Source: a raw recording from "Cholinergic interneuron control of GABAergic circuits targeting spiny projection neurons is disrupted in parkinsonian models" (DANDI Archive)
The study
The authors ask how striatal cholinergic interneurons, which release acetylcholine, influence GABAergic circuits acting on spiny projection neurons, and compare healthy mice with mouse models of Parkinson's disease.

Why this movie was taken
It is one of many repeated trials collected to compare electrically evoked acetylcholine release between control and model mice; it was not chosen for what it shows. This is a control male C57BL/6 mouse (mouse 3, slice 2, field 3, trial 2). A live 280 µm sagittal slice of striatum was imaged by two-photon microscopy (920 nm) with GRAB-ACh3.0, a membrane sensor that brightens when it binds extracellular acetylcholine. Left: fluorescence, fixed contrast. Right: dF/F against the 3 s before the pulse, from -20% (black) to +150% (white). The field is a disc 50 µm across; black corners and central dot are unscanned. The clip has 221 frames, about 0.05 s apart, from 0 to 11.3 s. One electrical pulse, from a bipolar electrode outside the field, is logged at 4.95 s. Three-frame smoothing blurs fast timing, spatial smoothing blurs fine detail, and flicker is photon noise. Motion and bleaching are uncorrected. No structures are labelled.

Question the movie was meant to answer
Does sensor fluorescence change around the pulse and, if so, when, where and for how long?

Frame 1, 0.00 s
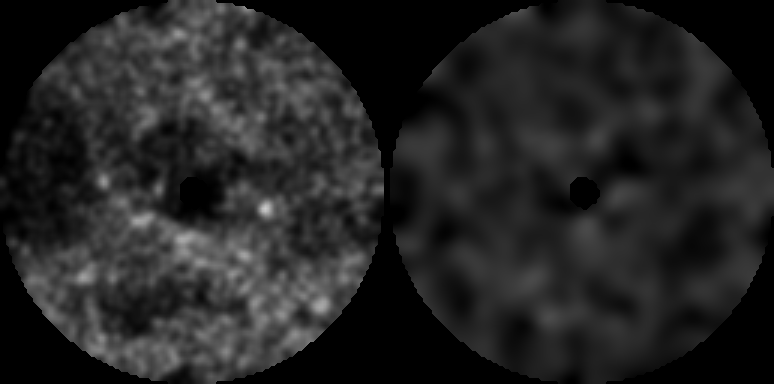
This slice of striatum holds a felt of dendrites and axons, mostly belonging to GABAergic spiny projection neurons, and GRAB-ACh3.0 displayed on membranes turns it into a detector of extracellular acetylcholine. Known from other work, cholinergic interneurons are only about 1–2% of striatal neurons, but their axons branch very densely and many fire spontaneously even in slices. Acetylcholine acts on muscarinic receptors on spiny neurons and on nicotinic receptors on some GABAergic interneurons and dopamine axons, while acetylcholinesterase quickly breaks it down. The coming pulse should drive many local axons at once, cholinergic ones among them, and so test how much acetylcholine this healthy tissue releases and how long it persists.

For now the tissue is unstimulated. Sensor-bearing neuropil forms a fine, uneven mesh around several dim areas, probably cell bodies, axon bundles or vessels with little sensor membrane; the few bright spots are probably sensor-rich processes. These differences mainly reflect how much sensor membrane is present, so they do not map acetylcholine. The dF/F stays near zero, with weak patches that photon noise can explain, so no release event is evident. Steady tonic acetylcholine could still be present, because it would be absorbed into the baseline.

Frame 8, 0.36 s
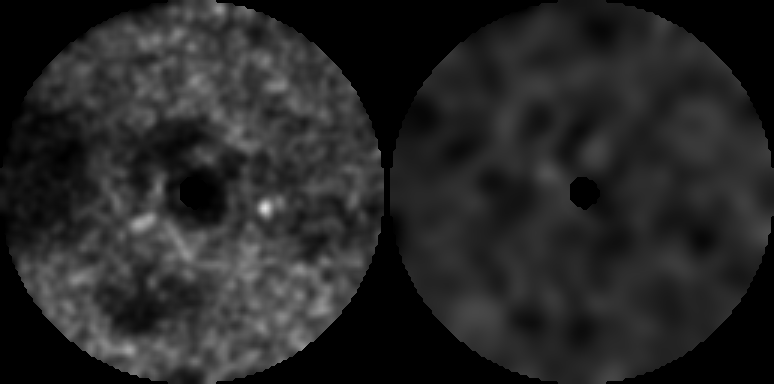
The unstimulated striatum stays quiet: acetylcholine at the sensor membranes shows no detectable transient over this third of a second. Faint dF/F patches form and dissolve from frame to frame in different places. The pair of paler and darker patches beside the central dim area at 0.31–0.36 s is no stronger than the others, and photon noise or a slight tissue shift at that sharp edge could produce it.

The dim areas and the brightest spot keep their places, which supports reading them as anatomy and sensor density rather than release sites. If cholinergic axons here are firing spontaneously, as they often do in slices, their release is probably too small, too brief or too steady to stand out, with acetylcholinesterase limiting its spread. The quiet signal therefore cannot show that the axons are silent. The neuropil as a whole sits about 4% above the reference level, more probably because the sensor is not yet bleached than because acetylcholine is higher.

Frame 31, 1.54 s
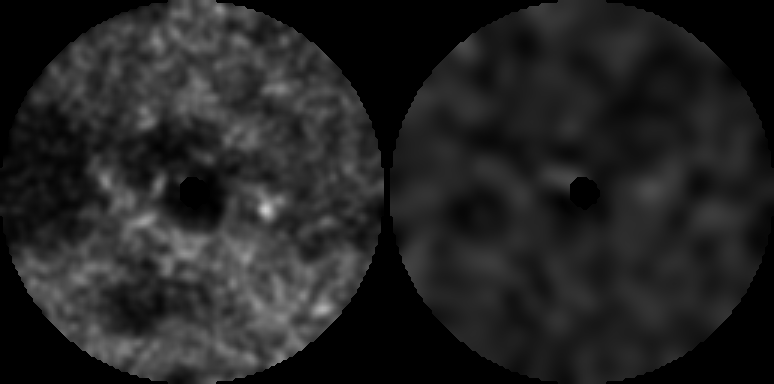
The resting striatum shows no detectable acetylcholine transient at the sensor membranes over another 1.2 s. The dF/F patches still change place from one moment to the next. The pale streak beside the central dim area at 1.54 s has a dark partner and was absent shortly before, so noise over sensor-poor tissue, or a slight shift at its edge, explains it better than release.

These moments come before the 3 s reference window, which opens at about 1.95 s, and the neuropil is still about 3% above that reference, down from about 4% at the start. So slow a fall, shared by the whole field, fits bleaching of the sensor; other slices in this dataset start a few percent high and sink in the same way. Falling tonic acetylcholine could look similar and is not excluded.

A synchronous burst among many cholinergic axons would be expected to brighten much of the neuropil together within a few frames, and none appears. Any spontaneous firing is probably sparse or unsynchronised, with acetylcholinesterase clearing each small release before it builds up.

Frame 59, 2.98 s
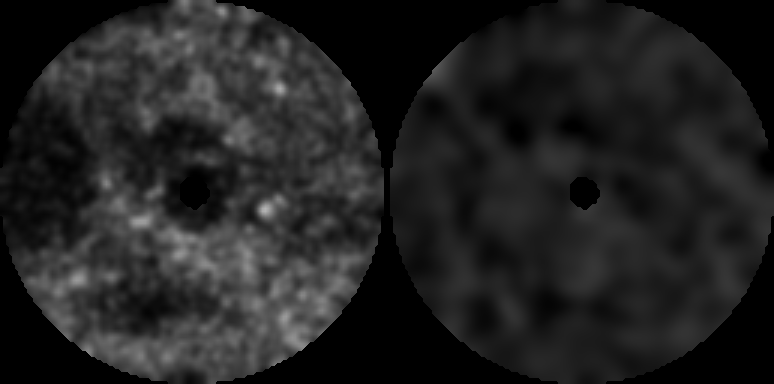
The striatum is still at rest about 2 s before the pulse, and acetylcholine at the sensor membranes shows no detectable transient. The pale streak beside the central dim area at 1.54 s is gone by 1.80 s and does not return at that spot, which favours noise over a persistent release site. The dark patches over the same sensor-poor area at 2.98 s were not there at 2.72 s, and dividing by a low baseline exaggerates photon noise there, so they are not evidence of falling acetylcholine.

From about 1.95 s these moments help define the reference, so an average near zero is partly built in. The whole neuropil nevertheless keeps sinking slowly, by about 1% per second, without any step, and no part of it clearly departs from that common decline. Bleaching explains so steady and shared a fall best. Any tonic release and its breakdown by acetylcholinesterase may be close to balance beneath it, although the sensor cannot tell a steady low level from none.

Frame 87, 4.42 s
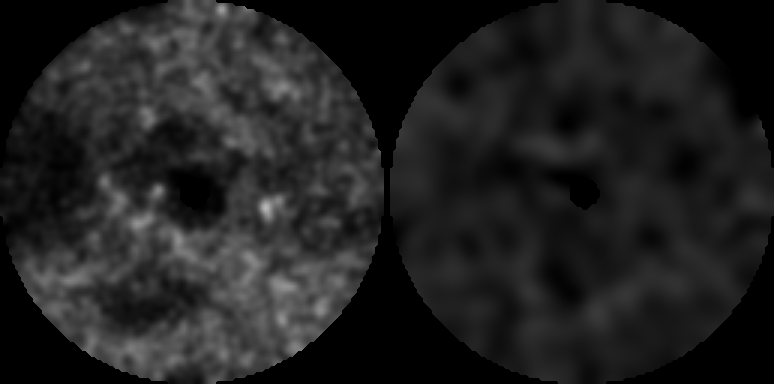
The striatum remains at rest about half a second before the pulse, with no acetylcholine transient that stands out from the flicker at the sensor membranes. A pale streak with dark patches on either side lies over the central sensor-poor area at 4.42 s, close to where a similar one appeared at 1.54 s. It was not there in this form at 4.16 s, and at 3.70 s and 3.96 s the patches nearby had different shapes. Patches recurring here fit a low baseline that magnifies photon noise, or slight tissue movement at the edge, better than a release site, although a small, brief local release cannot be excluded.

The surrounding sensor-rich neuropil, where a real rise should be easier to detect, shows no sudden change; it only continues its slow common decline, to about half a percent below the reference, as expected of bleaching. The cholinergic axons therefore probably enter the pulse without a recent large, synchronised burst, so a field-wide rise after 4.95 s would be hard to attribute to activity already under way.

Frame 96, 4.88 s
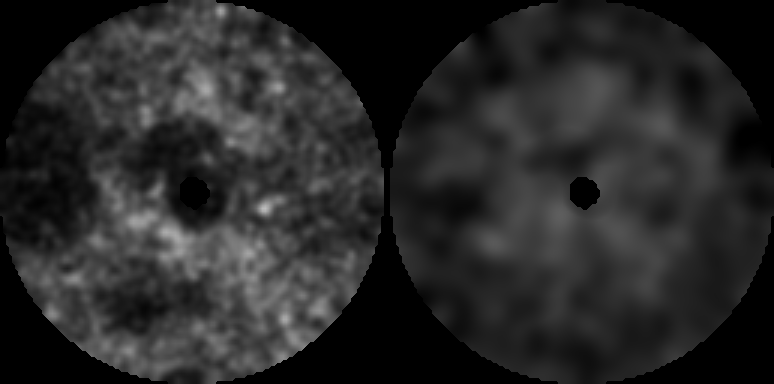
The striatal neuropil now shows the first clear rise in acetylcholine, as GRAB-ACh3.0 brightens together across the inner part of the field. It was flat through 4.83 s, then by 4.88 s gained roughly 15–30% dF/F in a single frame step, and the fluorescence rises too around the central dim area. This is broader and stronger than any earlier patch, so photon noise is unlikely.

The rise seems to precede the pulse logged at 4.95 s, but three-frame smoothing gives this frame a quarter of the next one, which would still be scanning when the pulse arrives. An evoked response leaking backward therefore explains it, without spontaneous release.

The outer field is still flat. Other slices in this dataset show the same inner-first rise at the same frame, although their tissue differs, so scanning from rim to centre is the likely cause rather than a central release site. Most likely the pulse excites many cholinergic axons at once, and their combined release begins to outrun its clearance.

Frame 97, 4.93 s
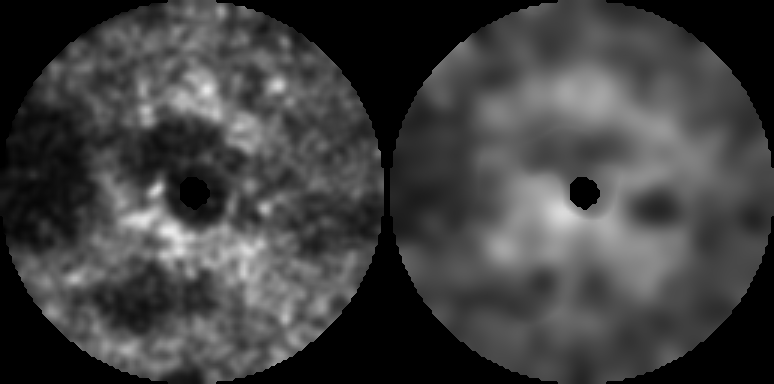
Acetylcholine is now building up quickly through the striatal neuropil, as GRAB-ACh3.0 climbs from roughly 15–30% to about 50–90% dF/F across much of the inner field within one frame step. The outer field has joined at a lower level, near 30%, so the rise is shared by the tissue, as expected if many cholinergic axons release together. If the label marks the start of the scan, this frame runs from 4.93 to 4.98 s and the logged pulse falls inside it: the rim would be read before the pulse and the centre after it, and the rim's partial rise would come from smoothing.

The response is uneven. The neuropil bordering the central dim area rises most, above 100% at one spot, perhaps from dense release sites, although noise near a low-baseline edge could inflate it. The interiors of the dim areas rise much less, fitting cell bodies or bundles with little responsive membrane.

The bright spot beside the centre barely responds, leaving a dark patch in dF/F. My earlier reading of it as a sensor-rich process is therefore weakened; autofluorescent material or trapped intracellular sensor is more likely, though slight movement could contribute.

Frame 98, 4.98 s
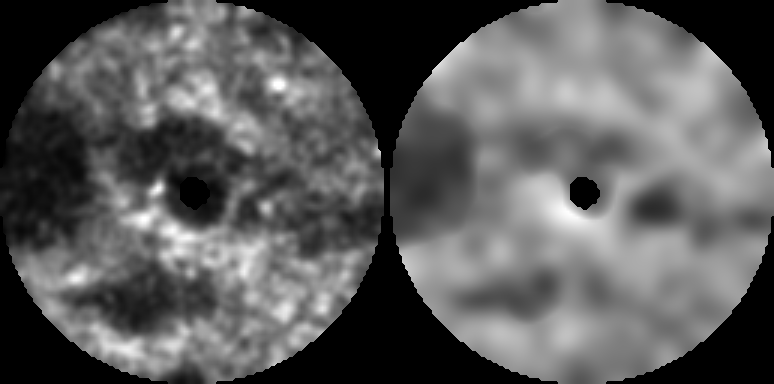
The striatum now responds with acetylcholine across the whole field. GRAB-ACh3.0 in the outer neuropil jumps from about 30% to roughly 60–95% dF/F, typically 80%, in one frame step, while much of the inner neuropil gains less and sits at a similar level. Release has therefore probably occurred nearly everywhere along the dense cholinergic axons. A wave diffusing outward from the centre is unlikely, since acetylcholine would struggle to cross some 20 µm in 50 ms with acetylcholinesterase breaking it down. This supports scan order and smoothing as the cause of the earlier lag.

The large dim area at the edge of the field and the smaller ones now stand out as low-response shapes, near 10–40% in much of their interiors, as expected of cell bodies, vessels or bundles where little sensor faces the extracellular space. The bright spot beside the centre still barely responds, strengthening the non-sensor or trapped-sensor reading. The neuropil bordering the central dim area nears the top of the scale, but its low-baseline edge makes a release hotspot uncertain. The tissue also shifts by about 0.3 µm as the signal rises, perhaps a stimulus-driven movement; that can distort dF/F at sharp edges but cannot make a field-wide rise.

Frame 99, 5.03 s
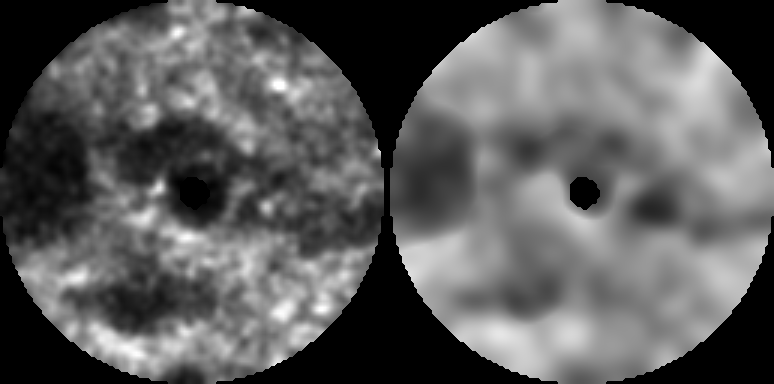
Acetylcholine in the striatum appears to be at or near its peak, with fast release giving way to a balance between remaining transmitter and its clearance. GRAB-ACh3.0 in the outer neuropil still creeps up, exceeding 100% dF/F in places near the rim, whereas much of the inner neuropil slips to roughly 60–80%. The inner field led the rise and now seems to lead the turnover, as expected if it is sampled at a later phase of the same response in each scan. A real difference in clearance is not needed to explain it.

One pulse probably drove a brief, synchronous burst of release, after which acetylcholinesterase began to prevail. However, sensor unbinding also shapes any fall, and one step is too little to establish decay.

The peak bordering the central dim area drops from near the top of the scale to about 100%, which weakens the case for a release hotspot. The dim areas and the bright spot remain poorly responsive.

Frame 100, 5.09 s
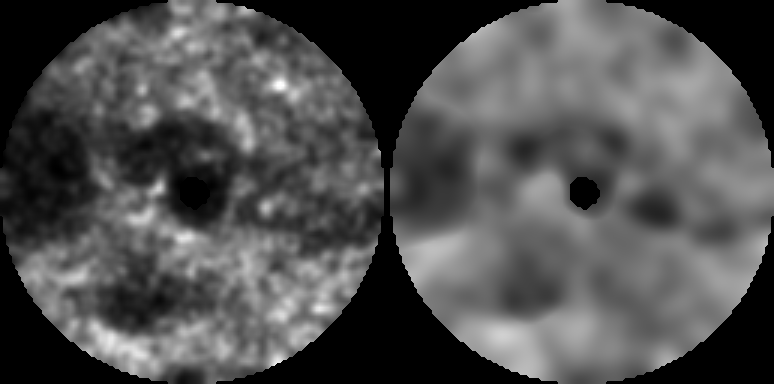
Acetylcholine signalling in the striatum has passed its peak and is now falling across the whole field. GRAB-ACh3.0 in the outer neuropil, still creeping up one step ago, drops from typically 85–90% to about 65–70% dF/F, while the inner neuropil slips further to about 50%. Because inner and outer tissue now decline together, the turnover I could not establish at 5.03 s looks real, and the inner lead still fits scan phase.

The evoked release was probably brief, with clearance now faster than any remaining release. Acetylcholinesterase is the likely main agent: in other striatal slices with the same sensor, inhibiting it lengthened single-pulse signals without changing their peak (PMC13449880). Diffusion may matter more within a few micrometres of each release site (PMC8878708, a model). In other work, acetylcholine also restrains its own release through muscarinic autoreceptors, which may help. Sensor unbinding probably slows the visible fall, so free acetylcholine may be dropping faster than the fluorescence.

A few patches of neuropil near the rim stay near 90%, but noise or the later sampling there could explain them without prolonged local release.

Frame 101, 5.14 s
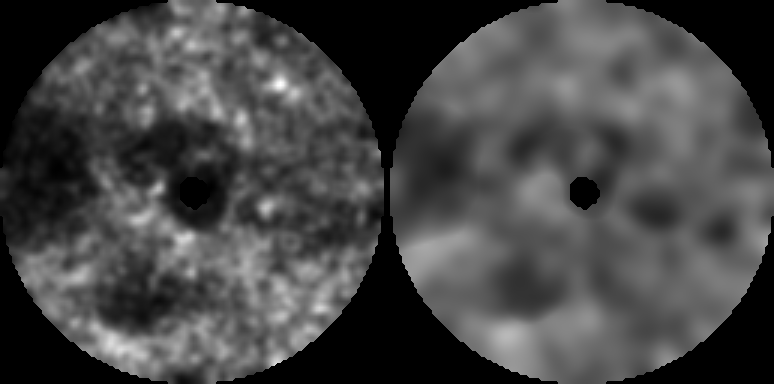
Acetylcholine keeps being cleared from the striatal neuropil. GRAB-ACh3.0 falls again across the field, from about 65–70% to 50% dF/F in the typical outer neuropil and from about 50% to 40% nearer the centre. Within roughly 100 ms of the field-wide peak the response has lost about 40% of its height, so a single pulse has left no sustained plateau. Acetylcholinesterase probably dominates now, with diffusion thinning what remains around each site. Because fluorescence cannot fall faster than the sensor lets go of its ligand, unbinding must also be fairly quick here, although it still hides the exact pace of clearance.

The neuropil near the rim beside the large dim area still holds patches near 80%. Adjacent smoothed frames share data, so their persistence is weak evidence of slower local clearance. The deepening dark patch toward the opposite rim lies over sensor-poor tissue, where noise is magnified. The bright spot beside the centre still barely responds.

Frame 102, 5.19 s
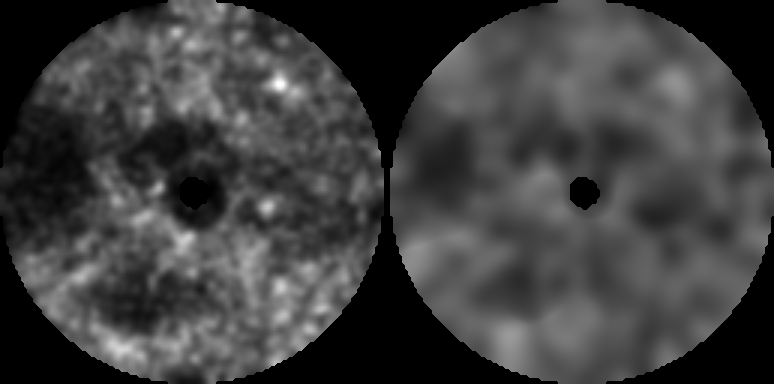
Clearance of acetylcholine continues through the striatal neuropil, but each step is now smaller. GRAB-ACh3.0 falls from about 50% to 40% dF/F in the typical outer neuropil and from about 40% to 30% nearer the centre. A slowing fall is expected when acetylcholinesterase breakdown, diffusion and sensor unbinding act on a shrinking pool, although one smoothed step cannot fix the time course. Nothing suggests a second burst of release.

The rim patch beside the large dim area eases only from near 80% to about 70%, well above its neighbours, so slower local clearance or prolonged release there stays possible, as does noise near the edge. The dark patch toward the opposite rim is no longer deepening, as expected of noise.

A different bright spot, farther out than the unresponsive one, lies within a patch still near 70% while its surroundings dim to about 40%. It could be a responsive, sensor-rich process, but noise or slight movement could also hold this patch up. The interior of the large dim area is already close to baseline.

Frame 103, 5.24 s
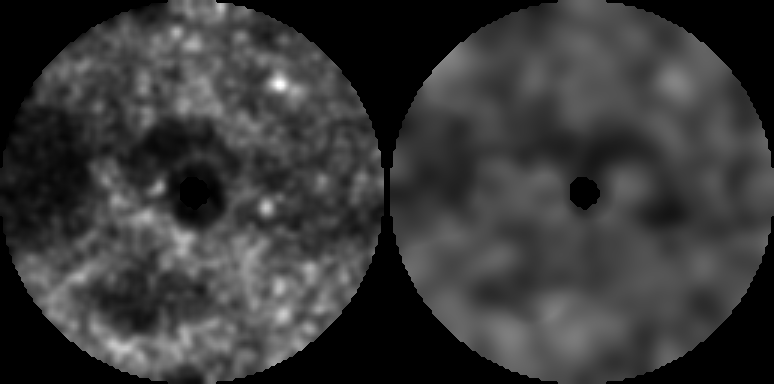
Acetylcholine is still being cleared from the striatal neuropil, but the fall has become gradual. GRAB-ACh3.0 loses only about 5–10% dF/F, reaching roughly 30% in the typical outer neuropil and 25% nearer the centre. The inner lead in the decline is narrower than at its height, as expected if the whole tissue follows one time course sampled at different scan phases: a fixed time offset matters less as the slope flattens. Acetylcholinesterase probably still dominates, with sensor unbinding shaping this slower part, and no renewed release is evident.

The rim patch beside the large dim area drops from near 70% to about 45%, much nearer its surroundings, so strong prolonged local release there now looks unlikely. The patch around the outer bright spot also dims, to near 60%, yet remains well above its neighbours at about 30%; its fall with the tissue favours responsive sensor, although shared smoothed data limit that inference. The bright spot beside the centre stays near baseline.

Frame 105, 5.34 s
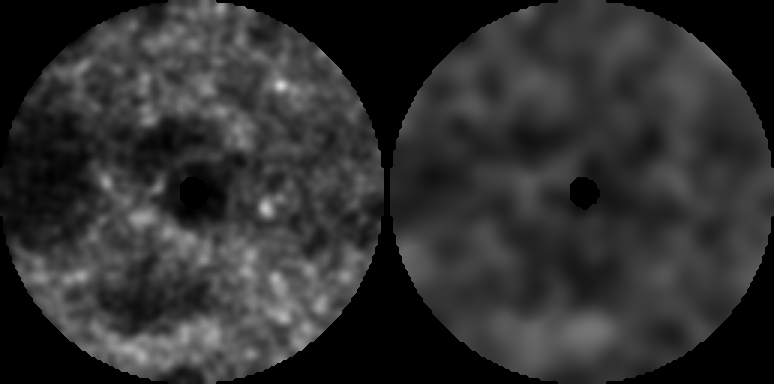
Most of the evoked acetylcholine signal has now left the striatal neuropil, about 0.3 s after the peak. GRAB-ACh3.0 falls through both steps, from about 30% to roughly 20% dF/F in the typical outer neuropil and from 25% to about 10% nearer the centre. It is still above the pre-pulse level, so either some free acetylcholine persists or sensor has yet to release its ligand; the fluorescence cannot separate these. No renewed release interrupts the decline.

The patch around the outer bright spot has lost most of its excess but remains slightly ahead, near 30% against just under 20% around it, a margin only about twice the flicker there. One patch of neuropil near the rim, beyond the smaller dim area, stays near 45%. Slower local clearance is possible at either place, but overlapping smoothed frames make such persistence weak evidence.

The bright spot beside the centre stands out less in dF/F because surrounding neuropil has dropped toward its level, which fits a structure that barely responded.

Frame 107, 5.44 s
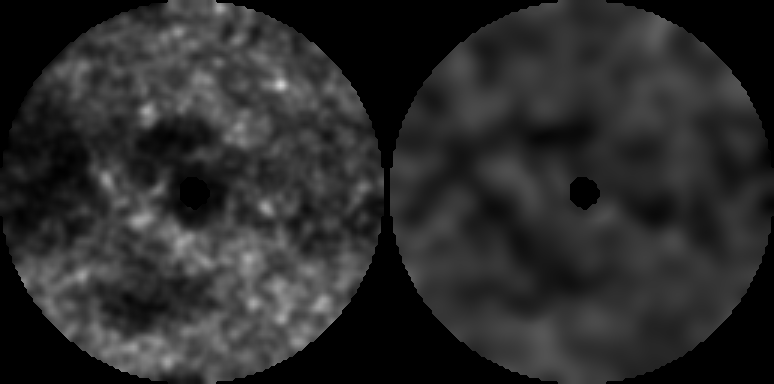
The striatal neuropil is nearing its pre-pulse state as the last of the evoked acetylcholine signal fades. GRAB-ACh3.0 slips from about 20% to 13% dF/F in the typical outer neuropil and from about 11% to 8% nearer the centre. This slow tail probably combines acetylcholinesterase removing residual transmitter with sensor still unbinding, so free acetylcholine may already be close to its resting level. No second release appears.

The rim patch beyond the smaller dim area falls from near 45% to about 10–25%, through an intermediate step, which makes prolonged local release there less likely.

Dark patches now reach or dip below baseline beside the central dim area and over the bright spot near the centre, which itself looks fainter. The tissue still lies about 0.3 µm from its pre-pulse position, so noise and displaced edges across these sharp contrasts explain the dips better than acetylcholine falling below its resting level, since the surrounding neuropil remains above baseline.

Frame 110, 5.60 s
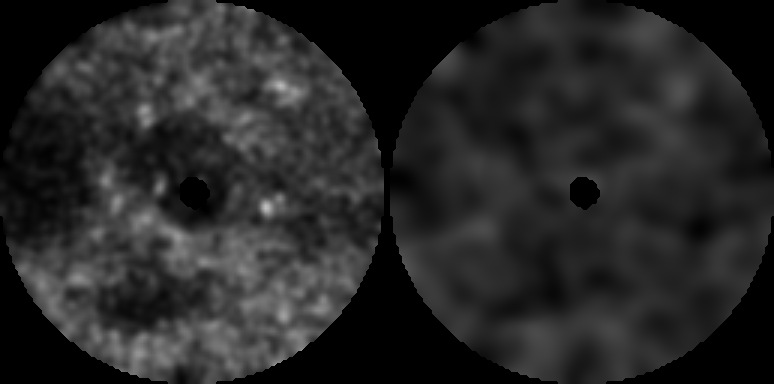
Acetylcholine signalling in the striatal neuropil has almost returned to its resting level, roughly 0.6 s after the peak. GRAB-ACh3.0 slips from about 13% to 6% dF/F in the typical outer neuropil and from about 8% to 4% nearer the centre, most of it by 5.55 s, with little further change at 5.60 s. The difference between inner and outer tissue is now hardly larger than the flicker, as expected once a shared time course flattens. Acetylcholinesterase has probably removed nearly all the evoked transmitter, with the last sensor still unbinding, and no rebound release appears.

The patch around the outer bright spot is an exception, holding near 25% while its neighbours are below 10%. Slower local clearance or unbinding is possible, but with the tissue still displaced a bright structure can also shift into that patch, and one trial cannot decide.

The dark patch bordering the central dim area persists at 5.50 s but is gone by 5.55 s, and the bright spot beside the centre regains its brightness, so both dips were probably noise or slight movement rather than acetylcholine falling below rest. Whether the small remaining excess is free acetylcholine, bound sensor or baseline drift cannot yet be told.

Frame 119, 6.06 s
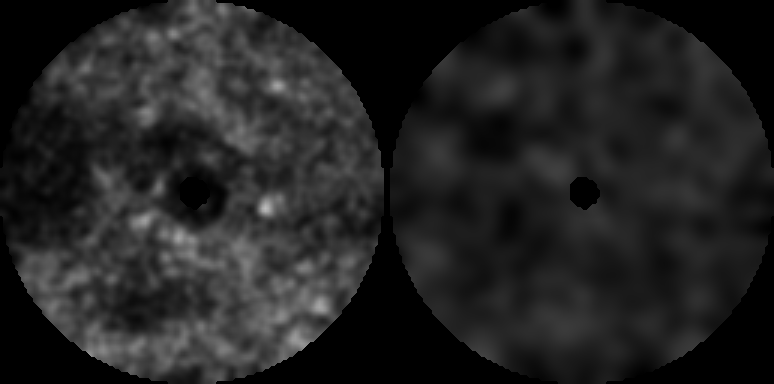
The striatal neuropil has come back close to rest about 1 s after the evoked peak. GRAB-ACh3.0 loses its last 5–10% dF/F gradually, and by 6.06 s most of the field lies within a few percent of the reference, inner and outer tissue alike. Because the small excess fades, it was probably mostly residual transmitter or sensor still unbinding rather than a lasting upward drift. The reference itself was sinking by about 1% per second before the pulse and had reached about 1.5% below zero, so a reading near zero could hide a remaining excess of a few percent.

No field-wide dip follows. In other work, cholinergic interneurons can pause after an excitation in slices as well as in animals (PMC5670143), which would lower tonic acetylcholine, but a shallow dip of that kind could be hidden in this flicker or cancelled by the tail.

Dark patches over the smaller dim area shift shape and fade by 5.96 s, and a pale patch near the rim at 5.91–5.96 s weakens by 6.06 s, so neither shows local release or loss.

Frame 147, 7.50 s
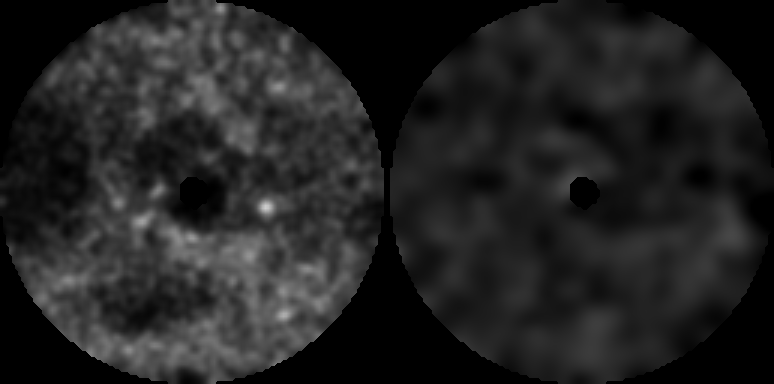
The striatum shows no second wave of acetylcholine release like the evoked one from about 1 to 2.5 s after the pulse. GRAB-ACh3.0 remains within about 3% of the reference in inner and outer neuropil alike. The field brightens by only 2–3% around 7.35–7.50 s, in sensor-poor areas too and without the evoked pattern, so a change in light or focus explains this better than release.

The single pulse therefore left no detectable sustained dip. Extending the slow pre-pulse decline would put the neuropil about 2–3% lower than it is, so a small residual excess is possible, but that depends on how bleaching is assumed to continue. If the cholinergic interneurons paused or rebounded, the change in tonic acetylcholine was too small to identify here, and their firing itself is not measured.

A pale patch near the rim appears at 7.04 s, is absent at 7.24 s and returns nearby at 7.50 s. Noise probably explains it, though brief local release is possible. The pale and dark bands beside the central dim area at 7.50 s resemble those seen before the pulse, so they are unlikely to be a consequence of it.

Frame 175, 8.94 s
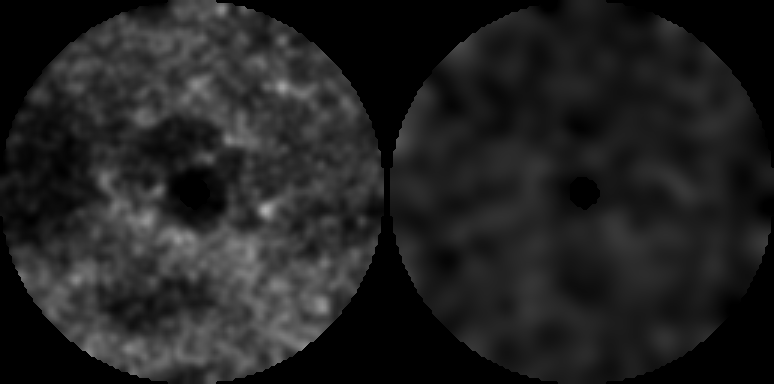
The striatum remains at rest from about 2.5 to 4 s after the pulse, with no delayed acetylcholine release across the field. GRAB-ACh3.0 in inner and outer neuropil alike averages about 1% below the reference. The neuropil is again sinking by roughly 1% per second, close to its pace before the pulse, so bleaching explains the slight deficit better than a late cholinergic pause.

The pale rim patch at 7.50 s is gone by 7.76 s, and a pale patch beside the central dim area at 7.76 s is gone by 7.96 s, so neither marks a persistent release site. The dim areas and the bright spot near the centre keep their places, with the tissue now within about 0.15 µm of its pre-pulse position, so the signal comes from largely the same neuropil that responded. Any spontaneous release is probably again sparse or steady, with acetylcholinesterase keeping it below detection.

